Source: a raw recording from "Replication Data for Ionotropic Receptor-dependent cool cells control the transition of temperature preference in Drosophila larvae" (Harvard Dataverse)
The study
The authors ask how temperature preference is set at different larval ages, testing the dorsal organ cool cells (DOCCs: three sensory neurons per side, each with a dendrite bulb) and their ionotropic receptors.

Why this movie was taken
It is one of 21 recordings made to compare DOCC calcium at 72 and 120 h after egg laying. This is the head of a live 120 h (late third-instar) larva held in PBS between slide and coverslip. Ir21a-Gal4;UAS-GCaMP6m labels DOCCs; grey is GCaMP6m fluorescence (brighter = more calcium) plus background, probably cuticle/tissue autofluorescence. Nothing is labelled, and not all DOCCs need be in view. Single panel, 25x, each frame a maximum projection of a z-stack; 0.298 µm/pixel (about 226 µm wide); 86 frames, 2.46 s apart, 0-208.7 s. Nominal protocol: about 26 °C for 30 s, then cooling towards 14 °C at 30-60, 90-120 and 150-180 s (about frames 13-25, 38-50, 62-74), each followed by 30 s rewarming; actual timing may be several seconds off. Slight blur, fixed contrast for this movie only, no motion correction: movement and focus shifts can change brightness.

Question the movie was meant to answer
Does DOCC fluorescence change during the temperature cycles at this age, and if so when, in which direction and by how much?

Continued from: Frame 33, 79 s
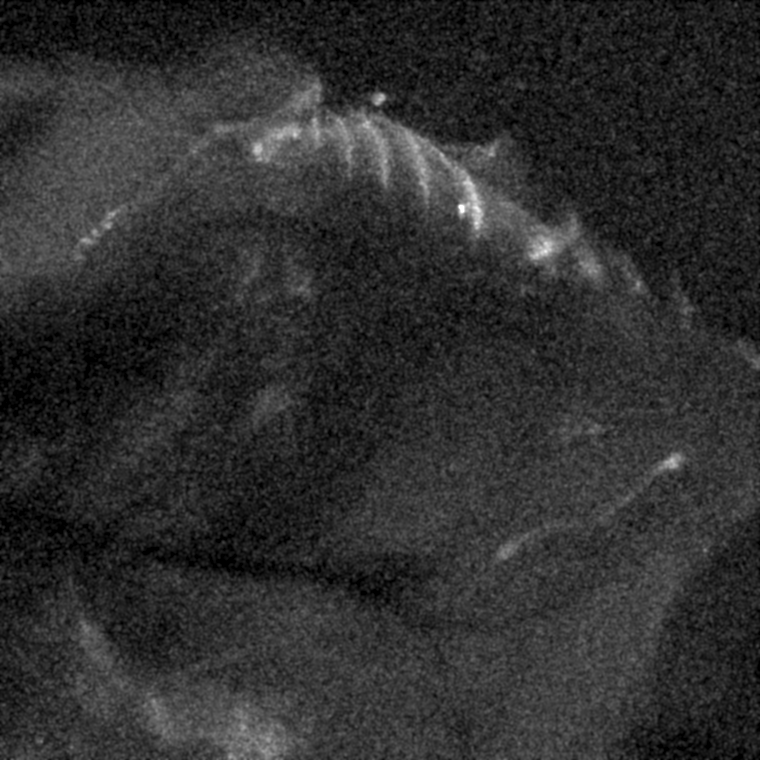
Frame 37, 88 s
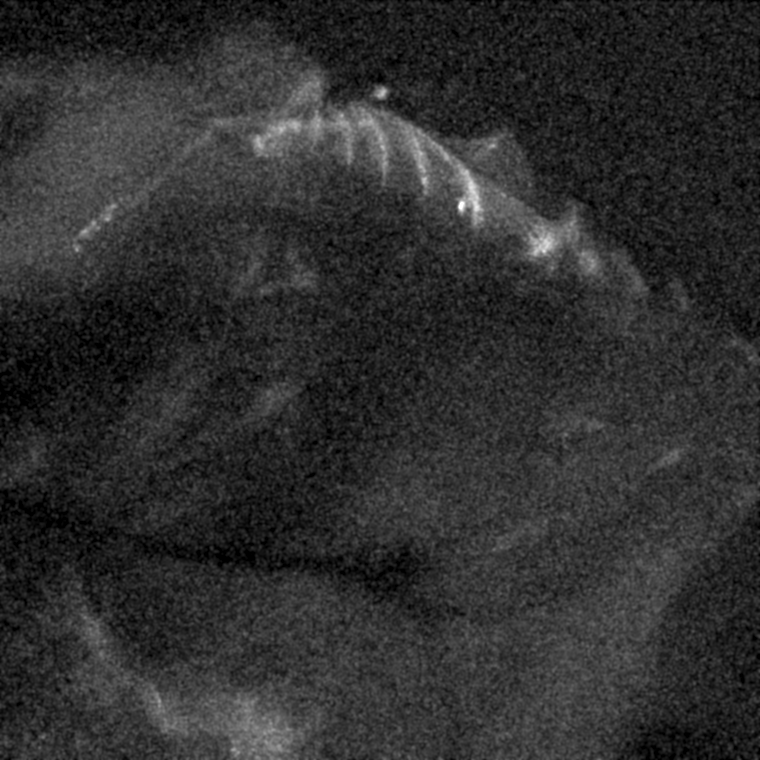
The cool cell has now switched off, just before the second nominal cooling step, and its soma has fallen well below its starting level. Soma and dendrite keep losing calcium signal through 81 and 83 s, and the bulb follows later, still standing out at 83 s before fading. By 86-88 s the cell is reduced to faint streaks at the soma and bulb, with almost no dendrite joining them, and change has slowed. The soma keeps only about a sixth of its initial warm signal above background, while the bulb remains above its own. The mouth cuticle stays at least as bright as at the start, so general dimming does not explain the loss, although a local focus change could exaggerate it.

Rewarming has probably removed most receptor drive, letting pumps and exchangers clear the calcium. A soma darker than at the start suggests that the cell was partly active at the first baseline, or that the tissue is now warmer or the receptors adapted; bleaching of GCaMP could add to it. The bulb's delayed fade fits residual calcium entry there or slower clearance. This reversal shows that the earlier signal was neither fixed autofluorescence nor lasting calcium overload. A second rise would show that the cell has recovered its sensitivity.

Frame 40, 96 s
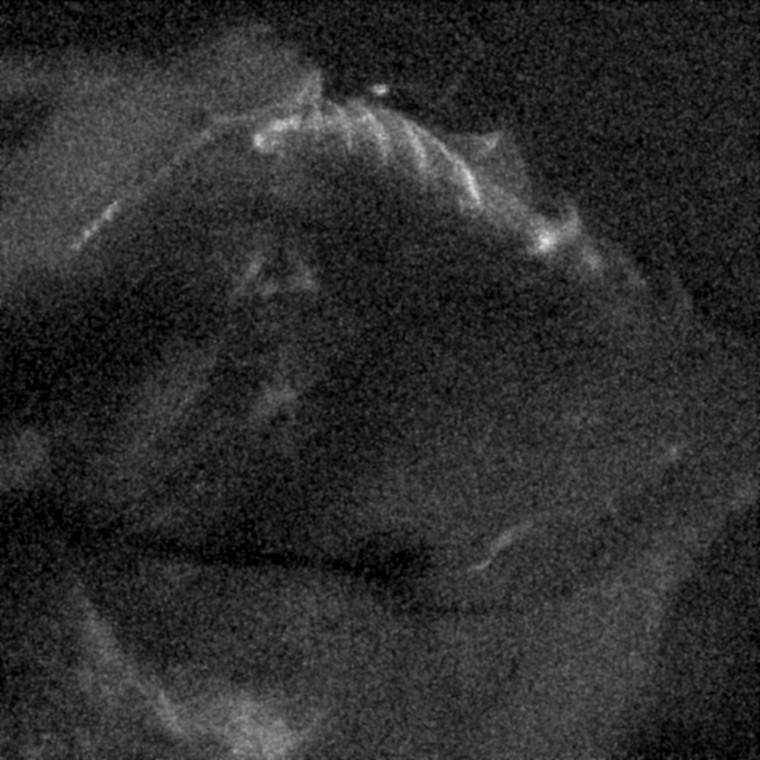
The cool cell appears to begin a second excitation, about 6 s after the nominal start of the second cooling step. Its soma stays at its low, switched-off level and its bulb hardly changes through 91 and 93 s, before the soma and the adjoining stretches of dendrite and axon brighten slightly within one frame at 96 s. Cooling has probably started to reopen the bulb's receptors, so the neuron depolarises and calcium enters around the soma again. The first sign of this rise, a visible axon stub, comes about 66 s after the first such sign at 29 s, near the 60 s nominal cycle, which favours a temperature-driven response over a random transient. The background dims at 89-91 s, as it did at the first cooling; if that marks the stage, the neuron is several seconds slower to respond this time.

The bulb stays dim at 96 s, again lagging the soma end of the cell; z-planes sampled at different moments could still produce this. The mouth cuticle barely moves and does not brighten alongside, but the streak is thin and sharp, so a local focus change could contribute. A sustained rise reaching the bulb would confirm the repeat.

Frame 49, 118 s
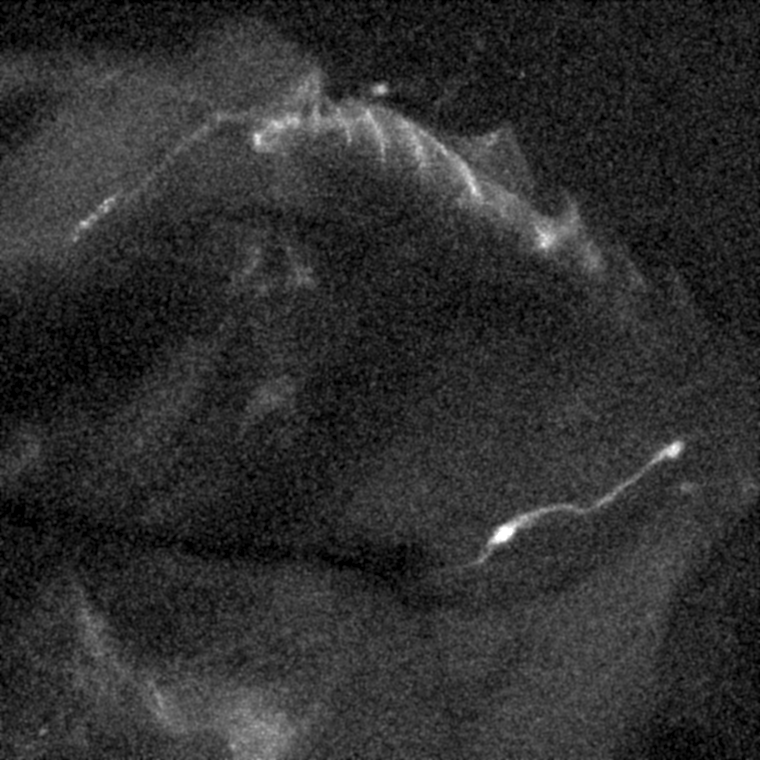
The cool cell has repeated its cooling response, so the streak at 96 s was the start of a real second excitation rather than a focus change. Its soma jumps toward the display ceiling by 98 s with the dendrite filling behind it, while the bulb is still dim; by 101 s the bulb is bright too, and all three hold a plateau through 118 s. The head hardly moves and the mouth cuticle stays slightly dimmer than during rewarming, which makes calcium entry the best explanation and strengthens the DOCC identification.

The receptors and calcium channels evidently recovered during rewarming, but not necessarily in full. The main rise comes about 67 s after the first, roughly 8 s rather than 2 s after the background dims at the start of cooling, and the saturated core of the soma is smaller; the bulb's plateau is only slightly lower. A receptor threshold shifted colder or a warmer starting temperature could do this, and saturation hides the true soma peaks. The repeated soma-first order suggests that the soma's voltage-gated channels load calcium quickly while the bulb fills more slowly, but consistent z-sampling could contribute.

The small spot about 11 µm from the bulb strengthens gradually from about 113 s and is plain at 118 s, again late in the cooling. It could be a weakly responding ending or a temperature-linked focus shift.

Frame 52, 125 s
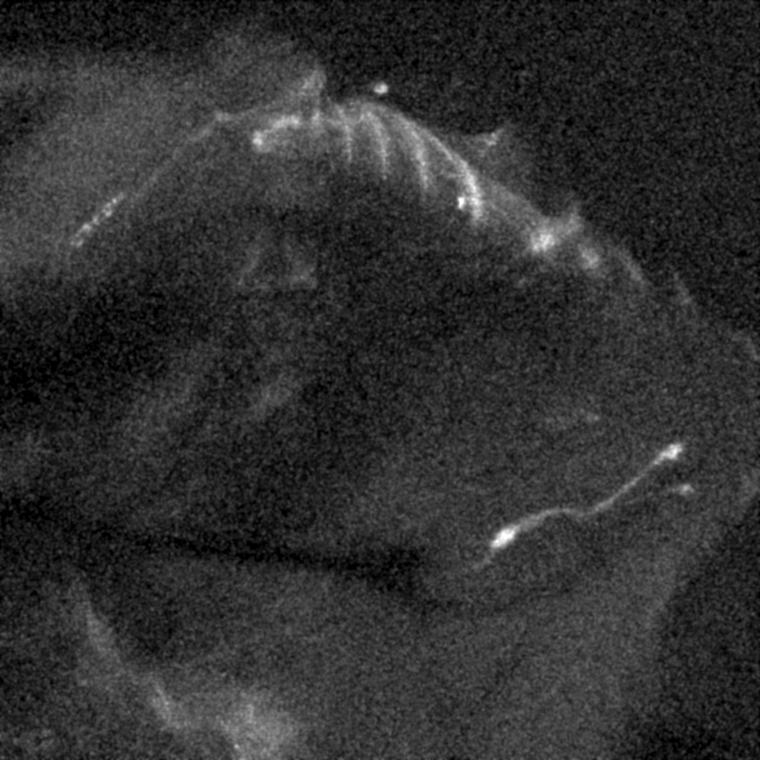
The cool cell remains excited about 5 s into the nominal second rewarming, but it is already starting to switch off. Its soma's saturated core shrinks markedly between 118 and 125 s, whereas at the same phase of the first cycle it was still large; the bulb has lost only a little. The dendrite thins slightly around its bend and the axon fades sooner, which fits early calcium clearance. Background and cuticle brighten at 118-123 s, as they did around 60 s, so the stage probably turned on schedule. The short persistence therefore suggests that tissue warming lags the stage, or that the bulb's receptors stay open until temperature has risen substantially, though for less time than before.

The spot near the bulb nearly doubles at 120 s, in step with the return of the deeper streak and the sharpening of the mouth folds, and a thin process now trails from it back toward the dendrite's bend, making a second sensory ending more plausible than cuticle. The step itself probably comes from a focus or tissue shift linked to the temperature cycle. Because the spot was already strengthening before the step, a weak calcium response in that ending remains possible.

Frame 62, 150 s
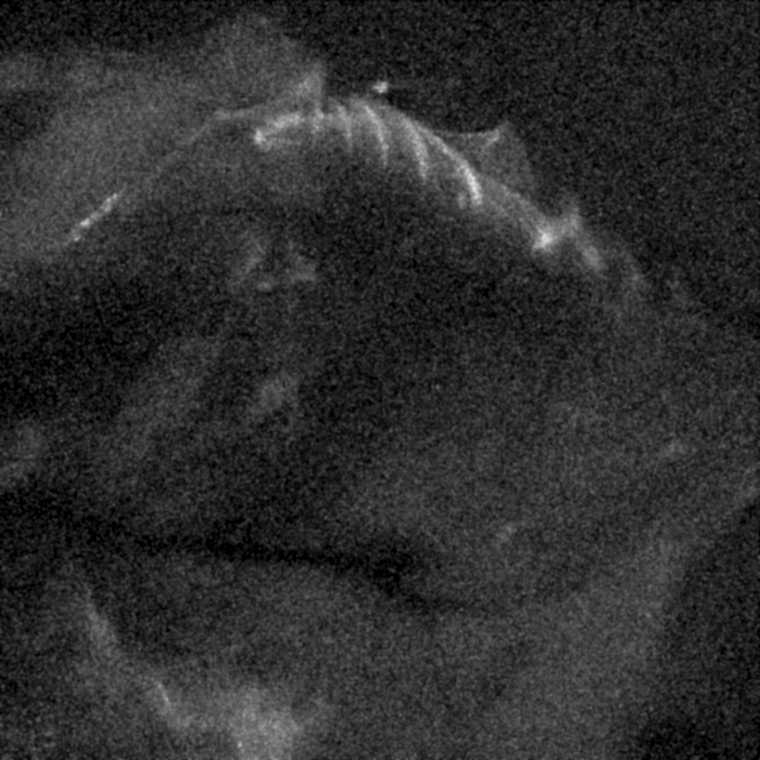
The cool cell switches off for a second time, again soma first and bulb last, and is dim by the third nominal cooling. Its soma loses most of its signal by 130 s and the dendrite follows, nearly invisible by 137 s. The bulb still stands out then and fades to a faint spot by 150 s. The repeated order fits lingering receptor current or slower calcium clearance in the bulb. The soma again sinks well below its level at the start of the movie, whereas the bulb does not. The mouth cuticle stays bright and sharp to 145 s, so focus does not explain the main loss, though softening by 150 s could exaggerate its end.

This response lasted about 31 s between the soma's main rise and fall, some 14 s less than the first. Warmer tissue or some adaptation could explain that.

The ending near the bulb fades by 130-133 s while the deeper streak persists to 145 s. A focus shift shared with the streak therefore explains the ending's sudden gain at 120 s but not its loss, which makes weak calcium activity in a second ending likelier, though local movement remains possible.

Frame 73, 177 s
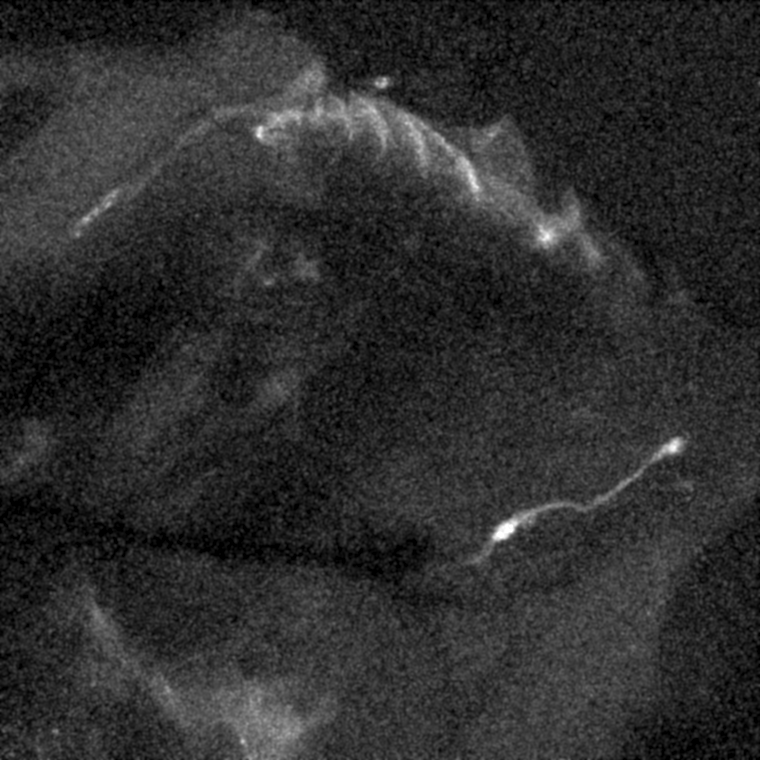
The cool cell responds to a third cooling, so its receptors and calcium channels have recovered twice, though the response again starts later and builds more gradually. Its residual signal sinks to its faintest by about 157-160 s, then the soma and the adjoining dendrite and axon brighten at 162 s. The soma reaches about half its plateau at 164 s and nears the display ceiling by 167 s, with the bulb bright by 167-169 s; all hold to 177 s while the mouth cuticle stays about as bright. The lag of the bulb behind the soma has now occurred three times, which fits rapid calcium entry at the soma, though z-sampling could repeat too.

The main rises, at about 30, 97 and 164 s, are 67 s apart. The background dimming that probably marks the start of cooling instead recurs near 29, 90 and 149 s, close to the 60 s schedule. The neuron's delay has therefore grown from about 2 to 8 to 16 s. The receptors may need deeper cold each time, through adaptation, or each cooling may start from a warmer tissue temperature. The soma's plateau also saturates less than in the first cycle.

The small ending near the bulb gains gradually from 169 s and is visible by 177 s, again during the plateau, modestly supporting a second, weakly responding ending.

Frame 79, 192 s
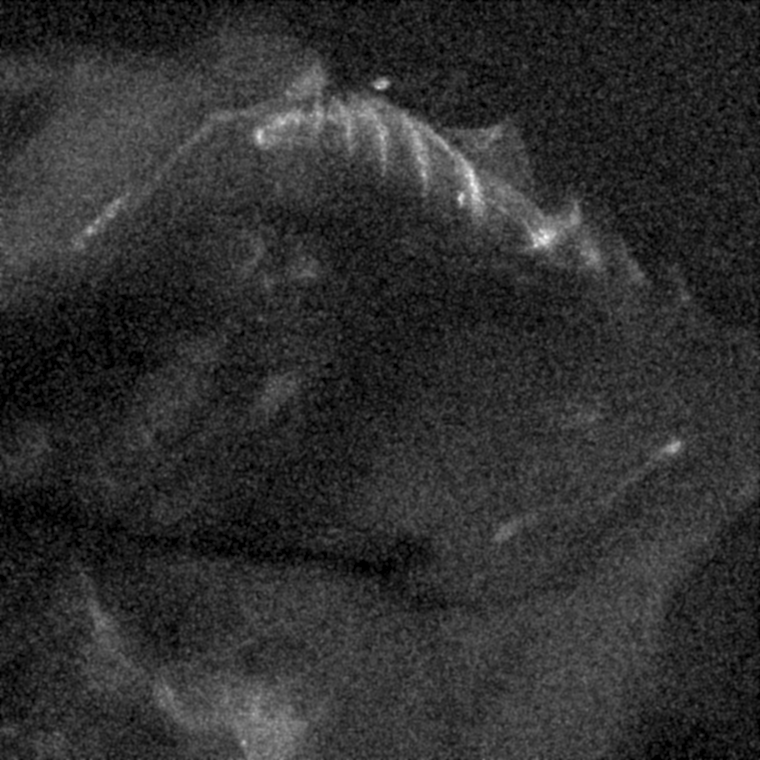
The cool cell switches off for a third time, so its calcium again reverses on rewarming. Its soma holds near the display ceiling to 182 s, dims at 184 s and loses most of its signal by 189 s; the dendrite fades alongside, and the bulb lags and still outshines the soma at 192 s. The mouth cuticle stays bright, so calcium clearance explains the loss better than focus does.

The responses have shortened, from about 45 to 31 to 22 s between the soma's main rise and main fall. Falls now come sooner after rewarming begins, from about 15 to 8 to 6 s, while rises come later after cooling begins, so the active window narrows at both ends around a rhythm of 60-62 s. Adaptation that makes the receptors need deeper cold could do this, as could a warming baseline or shallower cooling.

The small ending jumps to its peak at 182 s together with the deeper streak and the background, then is nearly gone by 189-192 s while the streak holds. The jump is probably focus at the start of rewarming; the gradual gain before it and the loss after it again fit weak activity in a second ending.

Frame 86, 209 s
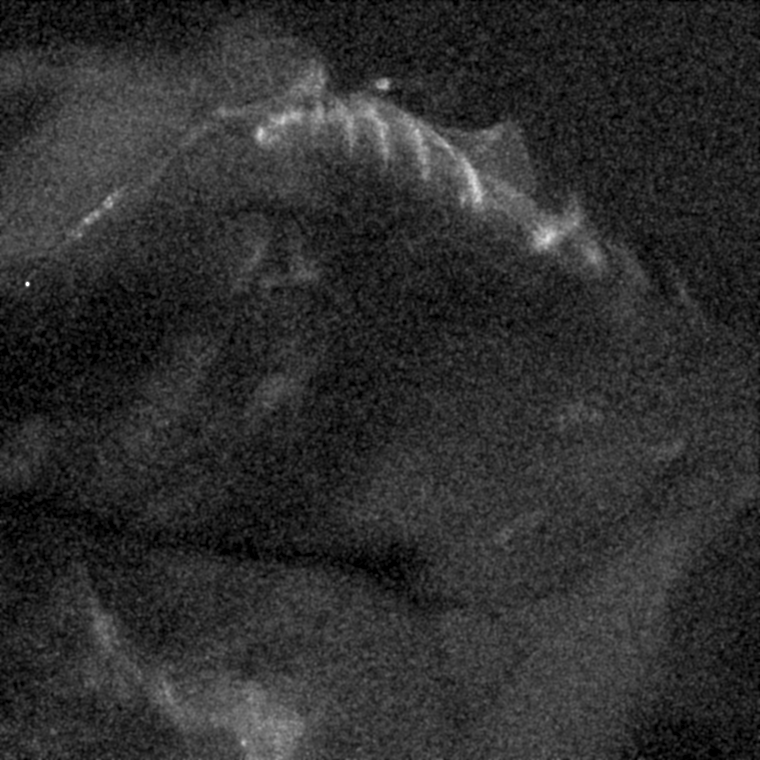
The cool cell completes its third switch-off, without a further excitation before the movie ends. Its soma and dendrite, already faint, sink towards background by about 196-201 s, while the bulb dims more gradually and is only a faint spot from 201 s. The soma again settles at roughly a quarter of its signal at the first warm baseline, so it ends below where it started; the bulb ends slightly above. The mouth cuticle stays bright and fairly sharp, so calcium clearance explains this better than lost focus. Rewarming has probably closed most of the bulb's receptors, and its late fade again fits residual entry or slower local clearance. A thin streak at the soma at 209 s is no stronger than frame-to-frame flicker.

Across the movie, this one probable DOCC at 120 h raised calcium with each of three coolings and lost it on each rewarming, so it remains cooling-responsive. Soma saturation hides the true amplitude. Without measured temperature, neither the narrowing responses nor the lowered soma baseline can be assigned to adaptation, and bleaching may add to the latter. Whether the other DOCCs respond remains open.

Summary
The DOCCs are head-tip thermosensory neurons. In other work, cooling opens an Ir21a/Ir25a/Ir93a-dependent receptor in the dendrite bulb, depolarising the cell and raising calcium, which GCaMP6m reports. One probable DOCC, with soma, dendrite, bulb and a short stretch of axon visible, went through three calcium cycles. It stayed dim but steady through the warm baseline, then its soma brightened abruptly at 32 s. Dendrite and bulb filled by 34-37 s, and calcium stayed high until about 71 s. It fell steeply by 79 s and was dim by 88 s, the soma well below its starting level. The second response began at 96 s, filled soma and bulb by 101 s, started to fade by 125 s and lost most soma signal by 130 s. The third began at 162 s, plateaued to 182 s and collapsed by 189 s, with no further rise by 209 s. Each time the bulb lagged the soma, on the rise and on the fall. The cuticle did not brighten alongside the rises, so calcium entry during cooling and clearance on rewarming, probably through receptor opening and closing, explain the cycles best.

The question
Yes: fluorescence rises in the nominal cooling periods and falls after rewarming begins, in all three cycles. First clear rises at 32, 96 and 162 s (frames 14, 40, 67) and steep falls at 76-79, 128-130 and 184-189 s (frames 32-33, 53-54, 76-78) show this. Background light from the head steps down near 29, 90 and 149 s and back up near 60, 120 and 181 s, probably thermal focus shifts, so the stage seems to have kept the nominal schedule; tissue temperature itself was not recorded. Against these steps, the soma's half-rise comes about 2, 8 and 16 s after cooling starts, and its half-fall about 15, 8 and 6 s after rewarming starts. Amplitude is answered only as a lower bound: above local background, the soma rises at least fourfold over its first warm baseline (ΔF/F of at least about 3) and the bulb more than tenfold over a baseline barely above noise. Soma saturation prevents a true peak or an exact comparison between cycles. The movie shows one probable DOCC in one 120 h larva and cannot by itself compare ages.

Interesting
1. The active window narrows from about 45 to 31 to 22 s, starting later and ending earlier in the cycle, and the soma rests at only about a sixth to a quarter of its first baseline between and after responses. A second 120 h recording from this dataset shows nearly the same narrowing and the same drop in soma signal, so this is not peculiar to one cell. Adaptation could be shifting the neuron's threshold colder, or the tissue could be warmer after each rewarming than at the start; bleaching could contribute to the lower soma signal. I am confident of the narrowing, not its cause. Repeating cycles with a thermocouple beside the larva would separate these.

2. The bulb lags the soma in every cycle: by about one frame on the rise and about 4-6 s on the fall. Voltage-gated channels may dominate soma calcium, while receptor current or slower extrusion sustains the bulb. The order is fairly secure, and recurs in the second 120 h recording, but soma saturation distorts both lags, lengthening the apparent lead on the rise and shortening it on the fall, and z-sampling could contribute. Fast single-plane imaging at lower gain, with channel knockdown, would test it.

3. A small ending about 11 µm from the bulb strengthens gradually late in each cooling, jumps when rewarming starts and fades within about 15 s. The jump coincides with the focus step, but a deeper streak that shares the step persists after the ending has gone, so the slow gain and loss are probably calcium. It could be a DOCC with a colder threshold: other work reports that B-type DOCCs switch on near 26 °C, against about 32 °C for A-type (PMC11459462). Another Ir21a-Gal4 neuron or moving tissue remains possible. Co-expressing a calcium-insensitive red reporter would correct for movement, and deeper z-stacks could trace it to a soma.

